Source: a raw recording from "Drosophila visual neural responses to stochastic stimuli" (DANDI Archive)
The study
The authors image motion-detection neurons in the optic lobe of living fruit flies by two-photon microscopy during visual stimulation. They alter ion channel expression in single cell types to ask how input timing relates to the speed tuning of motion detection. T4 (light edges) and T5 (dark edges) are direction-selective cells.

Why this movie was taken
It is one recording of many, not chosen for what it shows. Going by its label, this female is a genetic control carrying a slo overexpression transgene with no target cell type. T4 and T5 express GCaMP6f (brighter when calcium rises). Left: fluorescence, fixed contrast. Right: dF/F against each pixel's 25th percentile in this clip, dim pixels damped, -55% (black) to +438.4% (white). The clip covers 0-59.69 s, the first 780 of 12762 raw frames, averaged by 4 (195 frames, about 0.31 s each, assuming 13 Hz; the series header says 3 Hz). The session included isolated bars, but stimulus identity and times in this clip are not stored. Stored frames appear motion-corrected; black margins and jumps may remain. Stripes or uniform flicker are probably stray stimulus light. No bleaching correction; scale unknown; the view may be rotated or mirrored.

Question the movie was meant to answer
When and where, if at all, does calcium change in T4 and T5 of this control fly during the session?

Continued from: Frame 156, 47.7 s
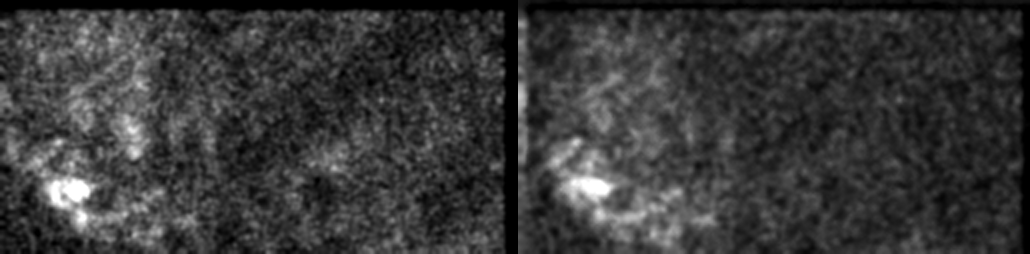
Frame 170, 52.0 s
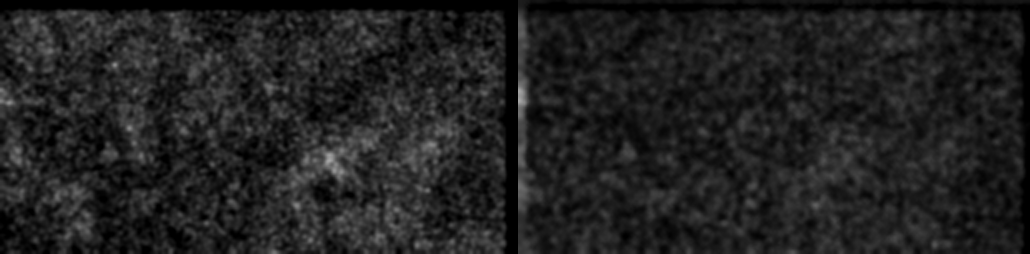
The fourth wave takes one more step, then T4 and T5 clear its calcium and return to near rest. At 48.0 s further neurites along the far margin light up, while the far group keeps about two thirds of its signal. By 48.3 s both are well down, the group at roughly a quarter of its peak and still falling, and the chain along the lower edge is near baseline. Calcium entry has probably stopped and pumps are removing what is left, at an ordinary pace for GCaMP6f. The margin is the limit of the view, so the wave may have continued beyond it.

The far group and chain rise faintly again at 48.9–49.8 s and fade by 50.5 s, too weak to call a second response. From 50.8 s, in the opposite half, dense neurites curving over a small dark profile brighten modestly, peak at 51.4 s and dim by 52.0 s. This is the same patch that rose weakly at 1.5–3.1 s, so a few cells there probably respond repeatedly. No ordered spread follows. The diffuse background falls to near its early level by 52 s, as stray light would if the screen darkened after the wave. The quiet again fits intermittent drive, with stimulus timing not recorded.

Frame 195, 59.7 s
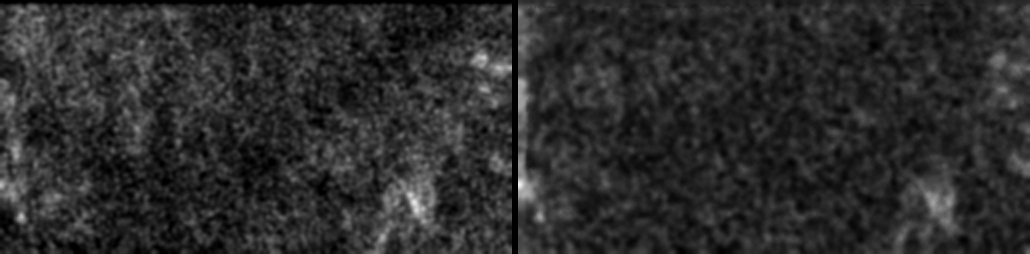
T4 and T5 stay near rest until about 57.5 s, then become active again as the clip ends, probably starting a fifth burst. The dense neurites over the small dark profile gradually lose fluorescence through 57.2 s while most of the neuropil stays flat, so this is probably a minor drop in resting calcium or a slow focus drift, not the end of a response.

At 58.2 s a patch in the opposite half rises, joined by a neighbour at 58.8 s, and both have largely faded by 59.7 s. A forked neurite cluster beyond the dark profile rises from 58.5 s at nearly one site and keeps strengthening, to about 135% dF/F at 59.7 s, when spots at both side margins are also raised. This closely repeats the opening of the first burst about 49 s earlier: the same patches brighten and fade while the same cluster grows. The background also starts to brighten at 57.8 s, as it did then. Such a repeat makes a recurring stimulus the likeliest cause and a chance movement of the brain unlikely, although the margin spots remain the least trustworthy.

The clip ends here, so no travelling wave or direction can be established for this burst. Across the minute, these control cells mostly rest between brief, local bursts that probably follow a repeating stimulus.

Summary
T4 and T5 compare delayed inputs from neighbouring points in visual space. When light or dark edges arrive in the right order, the cells depolarise, calcium enters and GCaMP6f brightens. For most of this minute the cells sat near resting calcium (0.0 s), interrupted by local bursts. Small, weak rises came first, at 0.3–3 s. The first strong burst began at about 8.9 s, passed through several neurite groups, and ended in an oblique band still active at 14.2 s and mostly cleared by 15.4 s. A second started in a corner at 23.7 s, swept across by 24.9 s and cleared by 26.2 s. The third was clearest: neurites were recruited stepwise across the neuropil from 33.8 to 35.4 s. The fourth began on the same side as the third at 46.2 s and reached the far side by 47.7 s, with displaced frames between. Activity from 58.2 s repeats the opening of the first burst. Neighbours lit up in turn while earlier groups kept their places, which fits retinotopic recruitment by a moving feature.

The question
Largely answered for when and where. Calcium clearly rises at about 8.9–15, 23.5–26, 33.5–36 and 46–48 s, and again from 58.2 s, with weaker scattered sites at 0.3–3 and 37–40 s. It rises in restricted neurite groups, not the whole neuropil; the frames at 14.2, 34.2 and 46.5 s show this, against rest at 0.0 s. The bursts are probably driven by the stimulus. In this fly the fifth starts like the first, about 49 s later. Four other control flies of the study burst near 10–13, 24–26 and 34–36 s of their own clips, and three of them near 46–48 s. The diffuse background, probably stray screen light, rises around the first and third bursts and falls around the second and fourth. Light edges driving T4 and dark edges driving T5 would fit, but this is an inference: the movie cannot separate T4 from T5, assign layers or preferred directions, or name the bars. Without a manipulated fly it says nothing about *slo*. Times assume 13 Hz; at the header's 3 Hz they would all be over four times longer.

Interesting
First, the first two waves ran one way and the third and fourth roughly the opposite way, over partly the same sites. A feature that crosses in one direction and later returns, perhaps a wide bar with a light and a dark edge, would explain both the order and the background light. I am fairly sure of the order, moderately of the cause. Known edges in each direction, imaged with layers identified, would test it.

Second, one site held calcium for about 3 s until 12.3 s while neighbours pulsed briefly, stayed active outside the third wave (33.8–35.4 s), and rose again from 58.5 s. Its cells may receive longer drive, or belong to a different subtype or layer from those that follow the waves. I am moderately sure it is the same site. Receptive-field mapping would show why it differs.

Third, active groups lost about half of their signal in roughly 0.3 s after their turn. That matches ordinary GCaMP6f decay (half-time about 0.3 s in other neurons, from values in PMC5138832), which favours 13 Hz over 3 Hz. Margins also shifted as bursts appeared at 33.8, 46.5 and 59.7 s, so fly movement may accompany or modulate activity. Frame timestamps, a calcium-insensitive red marker and behavioural recording would settle both points.

